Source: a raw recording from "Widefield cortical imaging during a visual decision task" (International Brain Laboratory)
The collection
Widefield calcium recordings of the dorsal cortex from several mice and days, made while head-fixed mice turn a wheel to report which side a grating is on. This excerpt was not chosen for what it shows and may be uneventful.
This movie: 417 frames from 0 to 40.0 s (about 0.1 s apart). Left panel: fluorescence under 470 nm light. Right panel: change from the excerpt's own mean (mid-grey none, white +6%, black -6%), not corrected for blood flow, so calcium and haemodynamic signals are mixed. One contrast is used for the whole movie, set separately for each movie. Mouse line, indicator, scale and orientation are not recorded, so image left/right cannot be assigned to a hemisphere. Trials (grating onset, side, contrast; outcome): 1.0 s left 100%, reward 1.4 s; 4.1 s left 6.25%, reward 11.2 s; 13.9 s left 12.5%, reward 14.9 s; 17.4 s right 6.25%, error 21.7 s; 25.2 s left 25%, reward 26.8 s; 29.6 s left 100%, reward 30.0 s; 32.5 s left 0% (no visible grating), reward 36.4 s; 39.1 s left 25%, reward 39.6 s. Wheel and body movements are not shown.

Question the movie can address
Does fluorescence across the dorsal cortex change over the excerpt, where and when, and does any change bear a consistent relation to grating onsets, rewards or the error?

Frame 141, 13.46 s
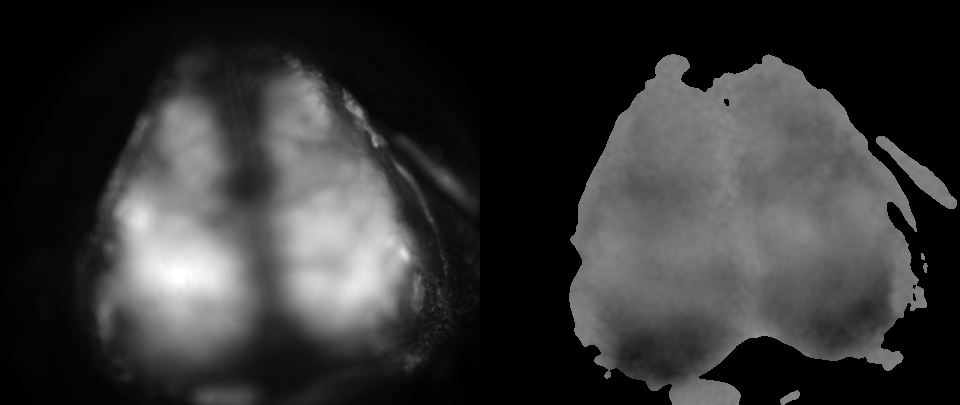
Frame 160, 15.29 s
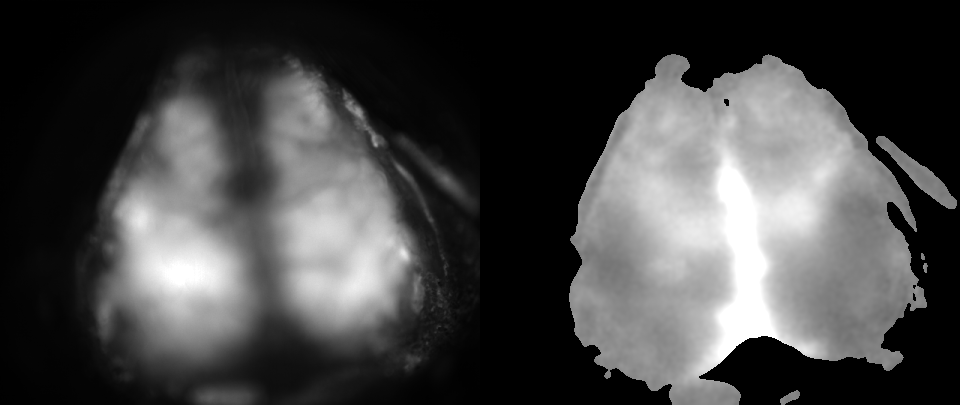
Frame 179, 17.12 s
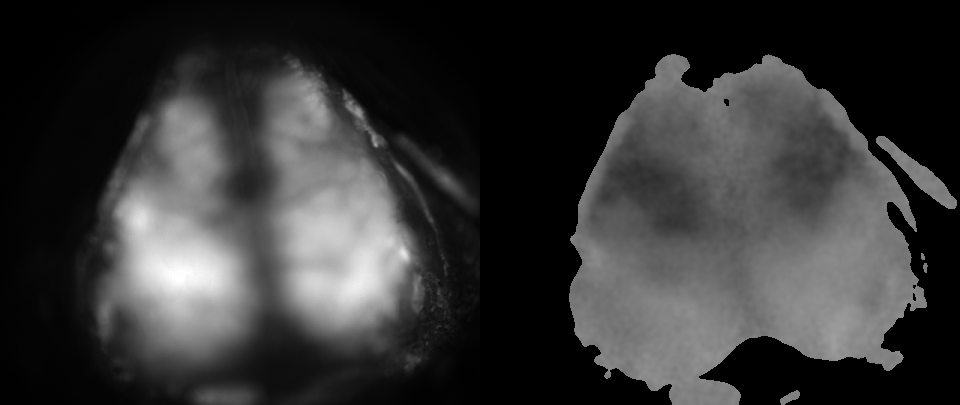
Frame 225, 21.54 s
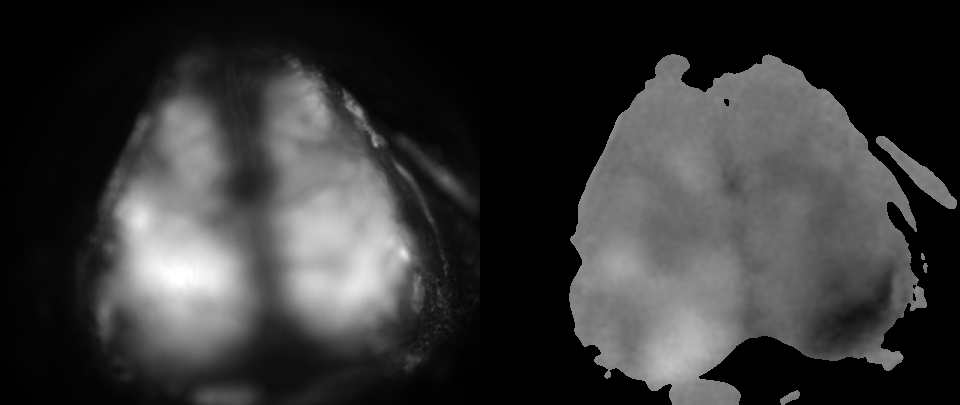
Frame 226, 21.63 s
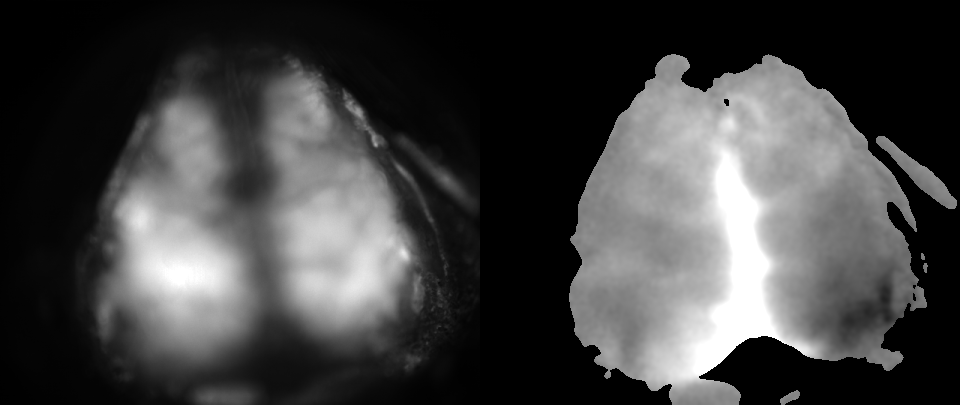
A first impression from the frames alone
Compact visual-area dips recur about 2 to 2.5 s after several outcomes. Seen: discrete posterolateral deficits appear at 13.46-13.65 s (outcome 11.2 s), 23.65-24.33 s (error 21.7 s), 28.85-29.23 s (reward 26.8 s) and 38.85 s (reward 36.4 s). The lag is similar after rewards and the error. At 23.94 s strips beside the sinus stay bright while the lateral spots are dark, so this is not general dimming. Exceptions: no such dip before 3.4 s or at 17.12 s, and only weak dimming near 31.9 s. Inference: this could be a timed change of visual state between trials (screen change, eye closure, suppression after task engagement) or delayed blood inflow. The notes treat these dips one by one as arousal fluctuations and do not describe a shared lag after outcomes. With so few trials the lag may be coincidence, and some dips also fall shortly before the next grating.

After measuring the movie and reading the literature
Visual cortex often dims after one mouse's mistakes
In one mouse, the back-outer and probably visual part of both hemispheres dimmed by more than 3% about two seconds after 5 of 9 wrong choices but after only 4 of 30 rewards; the cause is untested and two other mice, with two errors each, did not clearly show it.

What cannot be tested comes first. These excerpts have no violet channel, eye video, movement trace or screen log, so the cause is open.

The dips the first reader saw are real. In the main movie the back-outer cortex on both sides falls by 4.2, 4.6, 3.3 and 2.3% about 2 to 2.5 s after four of seven testable outcomes. The fall is in the raw fluorescence, with image shift of at most 0.12 pixel. Subtracting the excerpt mean cannot create one-second local dips, and the raw trace matches the right panel (r>0.999). Each excerpt is only 40 s, so the sample, not the processing, is the weakness.

The proposed link to outcomes in general does not hold; a link to errors partly does. Across four days of this mouse, a dip below -3% followed 5 of 9 errors and 4 of 30 rewards (p=0.014; without the main movie p=0.031). The result holds for three regions and five time windows, though weakest at 2.0-2.5 s. By day it was 1 of 1, 1 of 3, 3 of 3 and 0 of 2 errors. On 06-09 the difference was slightly the wrong way. In two other mice window means showed none after 4 errors, with one late minimum. The split was chosen after seeing the data.

Three of the five post-error dips follow trials with no visible grating, so loss of the grating is unlikely. Motor regions were quieter after errors on two days but not on 06-08, where the dips were largest; adjusting for motor and mid-cortex level leaves a difference of -1.7%. Blood inflow is disfavoured by half-widths of 0.48-1.35 s and no preceding brightening, yet not excluded. The region is also lower 0.3-0.8 s after errors, so this is not one event at a fixed lag.

I infer a brief visual-area state in the time-out of this mouse, through eyes, posture or neural suppression. That the area is visual is itself inferred, from position and a two-trial onset map.

The record has no paper. The nearest paper opened, the IBL brain-wide map (PMC12408349), reports correct and incorrect feedback differing in every recorded region within the first few hundred milliseconds; a longer-window figure could not be viewed. What remains new is the later, focal, bilateral decrease. Session-wide, violet-corrected averages with eye video would settle it.

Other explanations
1) Delayed blood inflow or haemodynamic response to the noise burst, about 22%. For: uncorrected 470 nm signal, lag of 1.5-2.5 s. Against: nine measured dips have half-widths of 0.48-1.35 s and no local brightening precedes them after errors. Not excluded.
2) General inter-trial stillness or low arousal unrelated to outcome, about 15%. For: dips often at low motor level; 4 of 30 rewards also show them; motor lower after errors in 2 of 4 movies. Against: adjusted difference remains; on 06-08 motor was not lower (+0.3%) and the dips were largest.
3) Grating removal or screen change, about 6%. For: nominal 2 s time-out after errors, grating held 1 s after rewards (another IBL passage gives 1-1.5 s inter-trial interval). Against: 3 dips after 0% contrast errors; error and reward dips do not align on nominal stimulus-off.
4) Chance or selection, about 7%. For: 9 errors, one mouse, error/reward split and windows chosen after seeing the data. Against: permutation tests, also without the main movie.
5) Motion, focus, scaling, excerpting: under 1%.

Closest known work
Nearest: PMC12408349 (opened, passages): same task; spiking differs between correct and incorrect feedback in every recorded region. Left as new: a later (1.4-2.6 s), bilateral, posterolateral fluorescence decrease after errors. A post-outcome difference in visual cortex as such is not new.
PMC7758730 (opened, passages): widefield, wheel task; 3-6 Hz state tracks engagement more than accuracy, globally; here a focal mean decrease. PMC5883328 (opened, passages): arousal alters sensory areas differently, hyperpolarises some visual areas, and blood signals follow running; not outcome-aligned. PMC13752079 (opened, passages): suppression of V1 units around reward, to +2 s; other outcome, spikes. PMC8324299 (opened, passages): widefield, noise after errors; analyses stimulus and action. PMC10506534 (opened, passages): saccades enhance or suppress visual neurons. PMC8137147 (opened, passages): task timing. PMC9905016 (abstract only): sound-evoked V1 activity predicted by body movements.

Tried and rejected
Equal dip after rewards and errors: rejected (4 of 30 against 5 of 9). A single 2-2.5 s lag: not upheld; error troughs on 06-08 are at 1.6-1.8 s and an early difference exists at 0.3-0.8 s. Motor or cortical history as full account: not sufficient. Grating disappearance: unlikely. Motion/scaling: rejected. Locating visual areas from onset maps: mostly swamped by movement and sinus signal. Generalising to FD_28 and FD_14: failed, 0 of 4 errors by window mean.

